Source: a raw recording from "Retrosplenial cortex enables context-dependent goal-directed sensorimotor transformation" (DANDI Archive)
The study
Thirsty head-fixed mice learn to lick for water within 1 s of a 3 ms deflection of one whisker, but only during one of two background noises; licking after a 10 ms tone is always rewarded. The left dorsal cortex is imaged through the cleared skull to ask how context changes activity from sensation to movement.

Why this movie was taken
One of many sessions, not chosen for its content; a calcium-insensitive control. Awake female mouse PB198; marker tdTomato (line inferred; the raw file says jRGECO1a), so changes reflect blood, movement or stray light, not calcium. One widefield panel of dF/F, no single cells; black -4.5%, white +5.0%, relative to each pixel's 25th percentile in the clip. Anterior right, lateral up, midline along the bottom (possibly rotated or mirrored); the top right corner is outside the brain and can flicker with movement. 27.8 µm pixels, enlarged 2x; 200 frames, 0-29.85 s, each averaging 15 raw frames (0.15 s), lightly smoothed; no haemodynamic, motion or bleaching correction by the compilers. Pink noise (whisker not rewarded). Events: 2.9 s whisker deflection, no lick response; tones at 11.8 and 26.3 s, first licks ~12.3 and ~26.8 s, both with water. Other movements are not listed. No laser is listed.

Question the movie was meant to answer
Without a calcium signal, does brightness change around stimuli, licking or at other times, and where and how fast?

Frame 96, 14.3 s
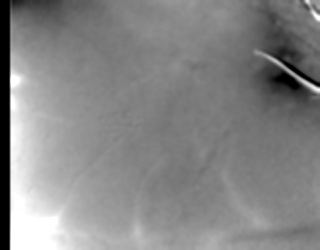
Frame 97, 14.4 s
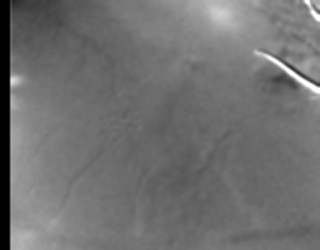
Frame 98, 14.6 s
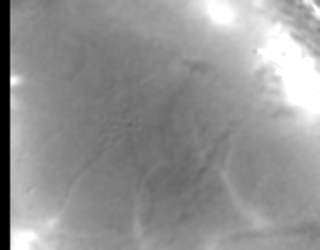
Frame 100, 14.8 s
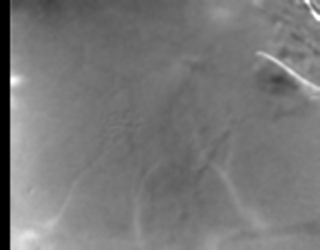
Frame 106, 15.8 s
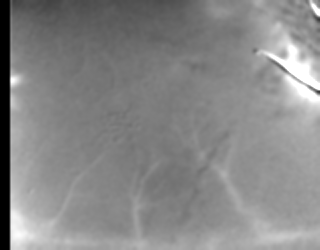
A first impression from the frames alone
A dim patch of tissue, a dark streak and pale veins coexist 2.5-5 s after the first tone: a candidate blood-flow response hidden under the movement signal. Seen: from about 14.3 to 16.2 s a patch of central tissue stays darker than its surroundings, while neighbouring veins are pale and the streak crossing the anterior vein is dark. The patch keeps its place while the anterolateral margin flips between dark and bright. A fainter dim zone appears nearby at 28.5-28.7 s. The notes treat dimming, streak and veins separately. Established: functional hyperaemia adds arterial and capillary blood, which absorbs more light, and sends better-oxygenated blood into veins, which absorb less red light. Inference: the three signs of opposite polarity could be one response in artery, tissue and vein. A uniform light change would not give opposite signs. Against this, the streak was bright at 12.0-12.8 s and shares relief-like texture, so displacement explains part of its contrast.

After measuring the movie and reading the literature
Cortex patch dims after one mouse moves
In one mouse whose brain glow cannot report nerve-cell calcium, a small patch of cortex near the paw area dimmed by 0.2-0.5% a few seconds after each of six movements, most likely because it held more blood, while the pale veins and the dark streak seen with it did not appear reliably alongside.

What cannot be settled comes first. The raw frames, a second wavelength and limb tracking are missing, so displacement cannot be registered out, and blood volume, oxygenation and paw movement are all inferred. The replication available in a second tdTomato mouse, PB195, failed: 0 of 3 licked events show the patch.

Within mouse PB198 the dim patch is real and repeatable. Against a plane fitted to surrounding vein-free tissue it falls by 0.21-0.52% at 2.5-3.5 s in 6 of 6 movement events across three movies, with at most 1 of 102 control sites as low each time. Five comparisons without licking do not dip beyond 0.06%. One of the six events has no recorded lick, so movement, rather than drinking, is the common factor.

The rest of the proposed response does not hold together as a set. Veins are clearly pale in only 3 of 6 events; after the second tone the middle and posterior veins are dark at 28.8 s, and after both tones veins brighten within 0.3 s, faster than local blood flow would act. The streak is at least partly displacement: its profile reverses (r = -0.84) together with an unrelated relief texture (r = -0.87), although it fades later than that texture, and an arterial share remains possible.

Could displacement also make the patch? For most of the window it could, since the two coincide. The evidence against is one event: at 16.2-16.8 s relief is about a quarter of its peak while the patch is undiminished, -0.27 observed against -0.10 predicted. An artery-like dark tree and pale veins following the unlisted movement in rec_16214361 also point to blood. A slow shift in focus is not excluded. Baseline subtraction, averaging and smoothing cannot create the dip.

The favoured account, at about 65% and for this mouse only, is a local rise in blood volume in or near paw sensorimotor cortex; the authors' forepaw offset falls about 0.5 mm away. Such responses are known. In jRGECO1a mice, locomotion raises total and oxyhaemoglobin in paw areas (PMC10592480); limb-area arteries dilate during locomotion (PMC7556878); large draining veins lose haemoglobin at its onset (PMC11931294). The passages retrieved from the source do not describe the patch. What remains is a caution: uncorrected red fluorescence can carry local changes of up to half a percent seconds after movement.

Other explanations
1. Displacement or focus change. About 20% as the main cause of the patch, about 65% of the streak. FOR: patch and relief are strong together at 14.4-15.6 s, every dip follows a movement, and PB195 with different optics does not repeat it. AGAINST: at 16.2-16.8 s the patch is undiminished while relief is about a quarter. A tissue patch fixed in position could still darken with a slow axial shift that the dot texture does not report, and this was not testable.
2. Stray light from the anterolateral margin. About 5%. FOR: the margin swings by several percent. AGAINST: plane removal leaves a local minimum; adding the margin changes R2 only from 0.57 to 0.58.
3. Systemic or arousal-linked blood change without local hyperaemia. About 10% for the patch, about 40% for the veins. FOR: whole-field dip with dark veins at 28.9 s; near-instant vein paling; published early loss of venous haemoglobin. AGAINST for the patch: 0-1 of 102 other sites dips as much.
4. Streak as a dilating artery. About 20%. FOR: outlasts the dot relief; in rec_16214361 its projection is still +0.42 at 22.1 s (quiet SD 0.12) when relief is soft; PB195 has a dark oblique streak with pale veins and little texture. AGAINST: bright at 12-13 s; already dark in frame 128 of rec_16214361, soon after movement onset. A bone suture is a further, untested identity.

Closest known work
Nearest, PMC10592480 (opened, passages): in awake Thy1-jRGECO1a mice locomotion raises total and oxyhaemoglobin and lowers deoxyhaemoglobin in forepaw and hindpaw areas. Same inferred place and process; uses reflectance and locomotion. What is left as new is only that a similar dip is visible in single-event tdTomato data of one mouse.
PMC7556878 (opened, passages): arteries in forelimb/hindlimb S1 dilate selectively during locomotion, measured at 3-4 s; vessel diameters.
PMC11931294 (opened, passages): early fall in haemoglobin in large draining veins at locomotion onset; a parallel for the fast vein paling.
PMC8285666 (opened, passages): tdTomato controls in a licking task show negative intrinsic signals in visual cortex and positive ones at midline and front; different place and sign.
PMC12119086 (opened, passages): about 1% GFP changes at locomotion onset, attributed mainly to blood vessels.
PMC11177117 (opened, passages): haemoglobin changes alter fluorescence; correction by reflectance.
PMC9010417 and PMC5003860: search openings only, not opened.

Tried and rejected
First patch measure used distant flanks (-0.9%); replaced by a local plane residual because the right flank receives stray light. First streak mask averaged across its two lobes; replaced by a perpendicular profile. SVD mixed vein and relief patterns and was not used. Template correlation alone rejected as decisive because of its quiet-period spread. An earlier draft counted PB195 as weak support; the event test gave 0 of 3 (+0.01, +0.09, -0.28 with 15 of 102 sites lower), so that was withdrawn. The patch location was picked from the tone-1 data, so that event is not independent; the other five are.
Processing: the per-pixel 25th-percentile subtraction adds a constant to each pixel and cannot create a time course; 15-frame (or 5-frame) averaging and 0.8 px smoothing blur fast motion but cannot place a dip lasting seconds. Lack of motion correction can create relief and streak, and a slow axial shift could mimic a patch. Display clipping affects margins and the posteromedial corner, not patch values. In rec_16214374, joined trials shift baselines: the no-lick trial starts soon after a dip, so its +0.15 is recovery, not a clean control.

